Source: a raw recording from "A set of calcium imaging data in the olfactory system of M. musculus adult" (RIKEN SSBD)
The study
The authors use in vivo two-photon GCaMP imaging in adult mice to compare activity during nasal airflow and during odors at several dilutions, in sensory neurons, their axon terminals in glomeruli, and mitral/tufted cells.

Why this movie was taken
It is one odor trial of many, and was not chosen for what it shows. Olfactory bulb of a living, tracheotomized mouse; GCaMP3 in mitral/tufted cells (dendrites in glomeruli, inferred). Odor: guaiacol 1:1000 (inferred from the file label), for 12 s; onset about 55 s, inferred from signal timing in sampled trials of the series, so the end would be near 67 s. Artificial sniffing, one cycle per 0.6 s (inferred). No stimulus or breathing trace exists. Both panels show the same 398 x 24 µm strip, 0.66 µm per pixel. Top: gray fluorescence, lightly smoothed. Bottom: dF/F against the mean of 48-53 s, 4 µm blur, offset not subtracted: black no change, red +30%, yellow +80%, white +150% or more, blue -25%, cyan -50%. 259 frames, 0.108 s apart, each the mean of 3 scans, from 48.0 to 75.9 s of an 81 s recording. No motion or bleaching correction. No structure is labelled.

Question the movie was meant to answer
Does fluorescence in this strip change around the odor exposure or with the sniff cycle, and if so where, when and for how long?

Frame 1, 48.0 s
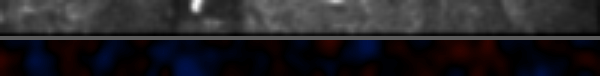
Mitral and tufted cells, the output neurons of the olfactory bulb, send apical dendrites into glomeruli, where each branches into a tuft. In mice generally, each glomerulus collects axons from sensory neurons expressing one odorant receptor. Their glutamate depolarizes the tufts, while periglomerular and short-axon cells inhibit both the terminals and the output cells. Calcium entering the tufts through voltage-gated channels and NMDA receptors brightens GCaMP3, so fluorescence follows activity indirectly and with a lag. With tracheotomy, nasal airflow is set by the artificial sniff rather than by breathing, and airflow alone can drive some sensory neurons. Guaiacol will test which glomeruli add an odor response to that background.

The network is now at pre-odor baseline. Mottled neuropil, probably dendritic tufts, fills broad patches separated by darker gaps; at typical mouse glomerular widths, this narrow strip could cut across several glomeruli. Two compact, very bright profiles at its edge may be strongly labelled somata or thick dendrites, but their resting brightness does not show that they are active. The dF/F holds only weak, scattered rises and dips that fill no whole patch, consistent with noise or small spontaneous fluctuations. One frame cannot reveal sniff locking, which GCaMP3's slow decay would blunt at 0.6 s per cycle.

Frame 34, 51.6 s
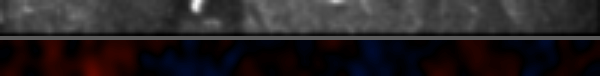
Before the odor is expected, nasal airflow alone is probably driving one group of mitral/tufted dendrites. The dim neuropil beyond the curved border brightens and dims about every 0.6 s, with six peaks between 48.5 and 51.5 s and swings of roughly 10%. The rhythm fills that territory and weakens sharply at the border. The neuropil just inside carries only about a quarter of it, part of which may be light from out of focus, and the patch at the opposite end has almost none.

The period matches the inferred artificial sniff. In mice, sensory terminals and tufted cells lock to breathing at baseline (PMC7378796), so mechanically sensitive or faintly stimulated sensory neurons could supply this drive. Tissue movement is a weaker explanation, because the outlines of the labelled processes do not shift at this period. The central neuropil varies by only 1-2%, in nearly opposite phase, which could be slight inhibition or an imaging effect. At 51.5 s the mottled neuropil at the opposite end rises by about 4% for a few frames, too weakly and briefly to interpret.

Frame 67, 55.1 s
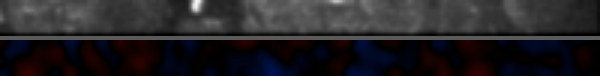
The mitral/tufted network shows no odor response at 55.1 s, though the neuropil beyond the curved border goes on pulsing with the presumed airflow. It peaks six more times between 52.1 and 55.1 s, on a mean that sinks by about 4%. Such regularity fits a drive renewed by each sniff better than spontaneous bursting of external tufted cells. The time is close to the inferred onset, but guaiacol must still be drawn in by a sniff, transduced by the sensory neurons and relayed to the tufts before GCaMP3 can report it.

The small rise at the end opposite the border is gone by about 52 s, so noise or a slight focal shift is more likely than a shared tuft swell. The broad central neuropil sits only 1-2% below its mean from 53.4 to 54.5 s, which is too little to infer periglomerular inhibition. Bleaching across the whole strip fits poorly, because the far end does not dim with the neuropil beyond the border.

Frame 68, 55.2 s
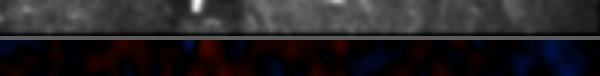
The mitral/tufted network has not visibly changed in this 0.1 s step, and no glomerular territory has begun an odor response. The dim neuropil beyond the curved border slips a few percent below its mean, as expected in the falling phase of its 0.6 s rhythm, so this dip belongs to the ongoing airflow-linked cycle and is not a new inhibition. Weak rises also appear in the darker tissue around the bright profile, but none fills a territory.

Outside that rhythmic territory the speed of the flicker is informative. GCaMP3 typically takes hundreds of milliseconds to decay, so small patches that swap between rise and dip within one frame are more likely photon noise or slight tissue movement than tuft calcium. If guaiacol has just arrived, silence is still expected: sensory transduction alone usually takes a hundred milliseconds or more, before synaptic relay and the indicator's own rise. A true response should grow over several frames and stay within one patch of neuropil.

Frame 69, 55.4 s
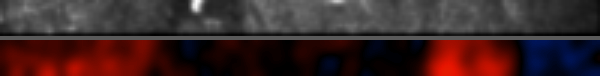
At least two groups of mitral/tufted dendrites have now been switched on, very probably by the first sniff carrying guaiacol. The neuropil just inside the curved border rises by up to about 27% across a patch roughly 50 µm wide, while the mottled neuropil at the opposite end rises by about 13% across almost 100 µm. Within about 0.1 s each fills its territory, unlike the scattered earlier flicker. The tufts are probably receiving glutamate from sensory axons whose receptors bind guaiacol, with external tufted cells perhaps amplifying it, and calcium is entering faster than GCaMP3 can fully report.

The central neuropil between them barely changes, so illumination or a whole-strip focal shift is unlikely. Airflow alone is also a weak explanation here, since these two territories hardly followed the preceding sniffs. The sharp edge at the border suggests a glomerular boundary. The tissue beyond it is about 7% below its mean, at the trough of its own 0.6 s rhythm, so this is not evidence of odor-evoked inhibition.

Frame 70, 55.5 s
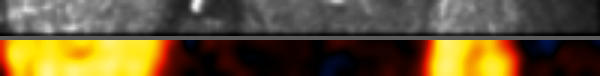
The two responding groups of mitral/tufted dendrites are now strongly recruited: GCaMP3 climbs from about 13-20% to roughly 80-90% above baseline on average in one 0.1 s step, and past 100% at the brightest points. The group opposite the curved border lagged at 55.4 s but has caught up, so any latency difference is probably below this frame rate. Each territory brightens almost throughout, as expected if sensory axons fire a near-synchronous volley and external tufted bursts, glutamate spillover and gap junctions spread excitation among the tufts sharing a glomerulus. GCaMP3's steep calcium dependence probably exaggerates the jump.

Both territories end sharply, and the larger also fades near the strip's end, so it is probably one glomerulus about 100 µm wide, on the large side for a mouse. The central neuropil and the bright profile in the dark gap stay near baseline, so drive remains glomerulus-specific. Small weaker spots inside both territories may be less responsive processes or noise. The neuropil beyond the border is leaving its trough, on schedule with its earlier rhythm, and gives no sign of lateral inhibition.

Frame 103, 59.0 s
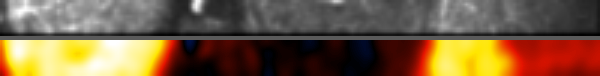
The responding mitral/tufted dendrites are now re-excited by each presumed sniff, and they follow different time courses under the same odor. The larger group peaks every 0.6 s, swinging between roughly 120-130% and the display ceiling, so fresh sensory volleys arrive faster than GCaMP3 can decay. The group inside the curved border instead stays near the ceiling (150% or more) from 55.7 to about 57.0 s with its pulses almost fused, then falls stepwise, one small pulse per sniff, to about 85% at 59.0 s. Receptor adaptation, depression at sensory synapses or periglomerular inhibition probably reduces its drive.

The dim neuropil beyond the border joins only 0.1-0.2 s after the others, reaching about 27% by 55.7 s and nearly 50% at 56.3 s. Its pulses are now larger than before the odor, between about 20% and 35-50%, so guaiacol probably adds to its airflow drive. It was near zero at 55.5 s, when its neighbour was about as bright as now, so light spreading from that neighbour cannot be the whole cause.

Central neuropil barely responds. The weak spot in the larger territory persists, favouring a less responsive process over noise.

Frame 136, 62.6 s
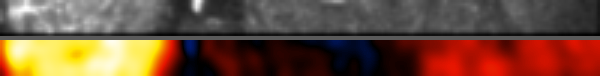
The mitral/tufted dendrites inside the curved border are losing their response, while the larger group opposite is re-excited by every presumed sniff under what is presumably the same guaiacol. The bordered group descends as a staircase: successive peaks fall from about 100% at 59.1 s to 71% at 60.3 s and 38% at 62.1 s, and its swing per sniff shrinks from roughly 25% to 10%. The larger group keeps peaks near 142-145%, close to the display ceiling, while its troughs deepen only slightly to about 108%, so a simple end to odor delivery is unlikely. A weaker odor supply could still silence a less sensitive glomerulus first. Probably receptor adaptation, synaptic depression or periglomerular inhibition reduces drive here. In other mice, strong odors can make the glutamate reaching mitral/tufted dendrites adapt over successive sniffs (PMC8059884), which favours a presynaptic part.

The neuropil beyond the border pulses steadily between about 22% and 37-45% while its neighbour falls about threefold, strong evidence that its signal is not spread from that neighbour. A small weak spot at the border supports two separate territories.

A slight dip recurs in the central neuropil; focal drift could cause it as well as lateral inhibition.

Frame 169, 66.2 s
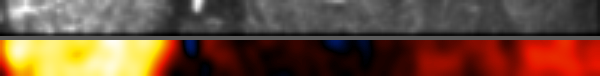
The larger group of mitral/tufted dendrites is still being driven by each presumed sniff after about 11 s of guaiacol. It swings every 0.6 s between roughly 95-105% and 135-143%, so calcium keeps entering with each volley and partly clears between them. Both peaks and troughs sink slowly, a mild adaptation compared with the other glomerulus.

The group inside the curved border keeps weakening, from about 30% to 16-20%, more slowly than before, as expected when adaptation or synaptic depression nears a steady state. Its pulses are now only about 7% deep. The neuropil beyond the border instead strengthens slightly: its peaks grow from about 37% at 62.9 s to 45-50% from 63.6 to 65.4 s, with troughs of 21-28%. It now exceeds its neighbour, a reversal of their order at onset, so the two territories probably receive different sensory input or inhibition.

The small dips recur beside the bright profile in the dark gap and at the one on the central neuropil's edge. Such anchoring, with a slow shift of about half a micrometre in the labelled outlines, favours slight tissue movement and weakens my suggestion of lateral inhibition.

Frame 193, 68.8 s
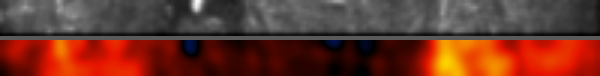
The odor drive is probably ending, and the two main groups of mitral/tufted dendrites respond in opposite ways. The larger group gives its last full pulses at 66.5 and 67.1 s, then misses the next one and drops to about 45% by 67.9 s and 32% by 68.1 s. Twenty full pulses since 55.4 s fit 12 s of odor at one sniff per 0.6 s. The fast fall suits the end of glutamate release plus GCaMP3 decay. A small pulse to 40% at 68.3-68.4 s shows that weak input still arrives, so the tail is more than slow calcium clearance.

The group inside the curved border is instead re-excited: from about 10% at 67.9 s it gives a small pulse to 20% at 68.2 s, returns to 11%, then jumps to about 60% by 68.8 s, filling its territory and revealing a thin process, probably a dendrite. Central neuropil does not follow, so focal drift is unlikely.

This rebound argues against my earlier idea that weakening odor supply silenced a less sensitive glomerulus. Perhaps its sensory neurons were held in depolarization block and fire again as guaiacol clears; release from periglomerular inhibition is an alternative. The neuropil beyond the border stays at 27-50% with shallower pulses after 67.4 s and no comparable jump.

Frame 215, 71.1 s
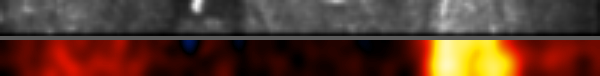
The mitral/tufted dendrites inside the curved border are now re-excited in pulses, very probably one per artificial sniff. Peaks come every 0.6 s and grow from about 63% at 68.8 s to 87% at 69.4 s and 100% by 70.0 s, while the troughs between rise from 33% at 69.2 s to about 55-63%. Central neuropil varies by only a few percent, so movement is unlikely.

Pulsing shows that each sniff renews excitation, with GCaMP3 decaying partly between volleys. That fits sensory neurons regaining firing as residual guaiacol thins; steady disinhibition alone fits less well, though it could amplify sniff-driven input.

The larger group recovers, but it also pulses, between about 17-24% and 30-38%, each peak trailing the bordered group's by about 0.1-0.2 s. Weak input therefore still reaches it with each sniff, at a slightly later phase. Its one thin process stays brighter than its surroundings and pulses with them. The neuropil beyond the border falls from about 30%, after a last peak near 37% at 70.1 s, to 15%, and its rhythm becomes irregular, suggesting its drive is fading while its neighbour strengthens.

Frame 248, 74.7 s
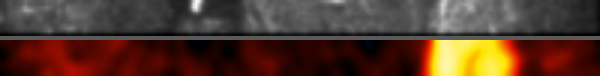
The mitral/tufted dendrites inside the curved border settle into a sustained, sniff-paced after-response. They pulse every 0.6 s with deep swings, from troughs of 63-74% to peaks of 107-117%, and both creep upward until about 74 s, some 7 s after the presumed odor end. That is far too long for GCaMP3 decay, and probably for simple post-inhibitory rebound, so excitation is still arriving with each presumed sniff. Airflow alone hardly drove this group before the odor. A sensitive receptor responding to residual guaiacol after depolarization block lifts therefore remains plausible: in mice, excess cAMP can silence sensory neurons through depolarization (PMC7198493). Persistent local excitation is an alternative, but it would have to follow the sniff.

The larger group fades slowly while still pulsing, from about 17-32% to 13-25%, with peaks about 0.1 s after those of the bordered group. Its thin process remains brighter than its surroundings and pulses too, suggesting slower calcium clearance or stronger residual drive there. The neuropil beyond the border falls to roughly 5-15% with weak, irregular peaks. Central neuropil varies by only a few percent.

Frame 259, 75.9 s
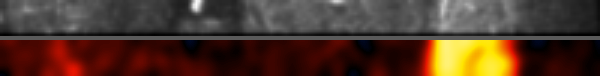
Two groups of mitral/tufted dendrites are still receiving excitation with each presumed sniff, about 9 s after the presumed odor end. The group inside the curved border peaks at 74.8 and 75.4 s, at about 115% on average and near 140% in its brightest part, with troughs near 70%. The pulses continue a regular 0.6 s series with no sign of recovery, and their peaks have stopped growing. The larger group, which looks almost recovered, peaks at 74.9 and 75.5 s at only 22-24% and falls to 10-12% between, each time about 0.1 s after the bordered group. Central neuropil varies by only a few percent, arguing against sniff-linked movement.

The larger group's tail therefore probably reflects repeated weak drive, from residual guaiacol or sensitized airflow responses, more than slow calcium clearance. Its thin process is still slightly brighter than its surroundings. A fixed weaker band in the bordered territory fits less responsive processes. Neuropil beyond the border returns to within about 5% of baseline, while its neighbour has not recovered when the movie ends.

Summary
Mitral and tufted cells receive odor input through dendritic tufts in glomeruli. In mice generally, each glomerulus pools axons of one receptor type, and local interneurons shape the output. GCaMP3 reports the resulting calcium with a lag.

Before odor, neuropil beyond the curved border already pulsed every 0.6 s by roughly 10%, probably driven by airflow; the rest changed little. At 55.4 s two other groups of dendrites switched on together, reaching roughly 80-90% by 55.5 s. The larger group (about 100 µm wide, probably one glomerulus) then pulsed with each presumed sniff, between 95-130% and the display ceiling or just below, until its last full pulse at 67.1 s, and fell to about 32% by 68.1 s. The group inside the border (about 50 µm) reached 150% or more, fell stepwise from about 57 s to 10% at 67.9 s, then rebounded in sniff-paced pulses to peaks of 100-117%, still present at 75.9 s. Neuropil beyond the border followed the others by 0.1-0.2 s, pulsed between about 20 and 50%, then returned near baseline. Central neuropil barely responded. Guaiacol therefore probably drove separate glomeruli whose input or inhibition differed in time course.

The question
Yes to both parts. Fluorescence changes around the odor in three territories: two rise at 55.4 s and the third at 55.5-55.6 s. The larger group responds for about 12 s with a weak pulsing tail. The bordered group responds early, fades, and rebounds after the presumed odor end (from 68.7 s to the end). The third is weaker and fades from about 70 s. The same sequence appears in three other guaiacol trials of this field. Odor timing is inferred, so "during" and "after" are provisional.

Fluorescence also follows a rhythm of about 0.60 s: beyond the border before odor, in all three territories during it (weakly where the bordered group has faded), and afterward strongly in the bordered group and weakly in the larger. Its phase is similar in all four trials, which argues against free breathing, and labelled outlines do not shift at this period. No airflow trace exists, so calling it the sniff rests on the inferred period.

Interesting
1. The bordered group fades during odor and rebounds afterward, one pulse per sniff. Its sensory neurons may enter depolarization block and recover as guaiacol thins; release from inhibition is an alternative. The rebound is repeatable across four trials, its cause is not shown. Test: image sensory terminals of the same glomerulus across concentrations, with a measured odor trace, then block GABA receptors locally.

2. Neuropil beyond the border follows the presumed sniff before odor. Airflow is the likelier drive (moderate confidence): residual guaiacol from earlier trials should also excite the bordered group, which pulses strongly after odor but hardly before it. This territory also exceeds its neighbour late in the odor, then fades as the neighbour rebounds. Test: vary or stop clean airflow before any odor, and silence periglomerular cells.

3. After odor, the larger group's weak pulses trail the bordered group's by about 0.1-0.2 s in every cycle. Different receptor kinetics, odor arrival or local inhibition could set this phase (low confidence). Test: record airflow, image terminals and dendrites together, and compare phases across sniff rates and concentrations.

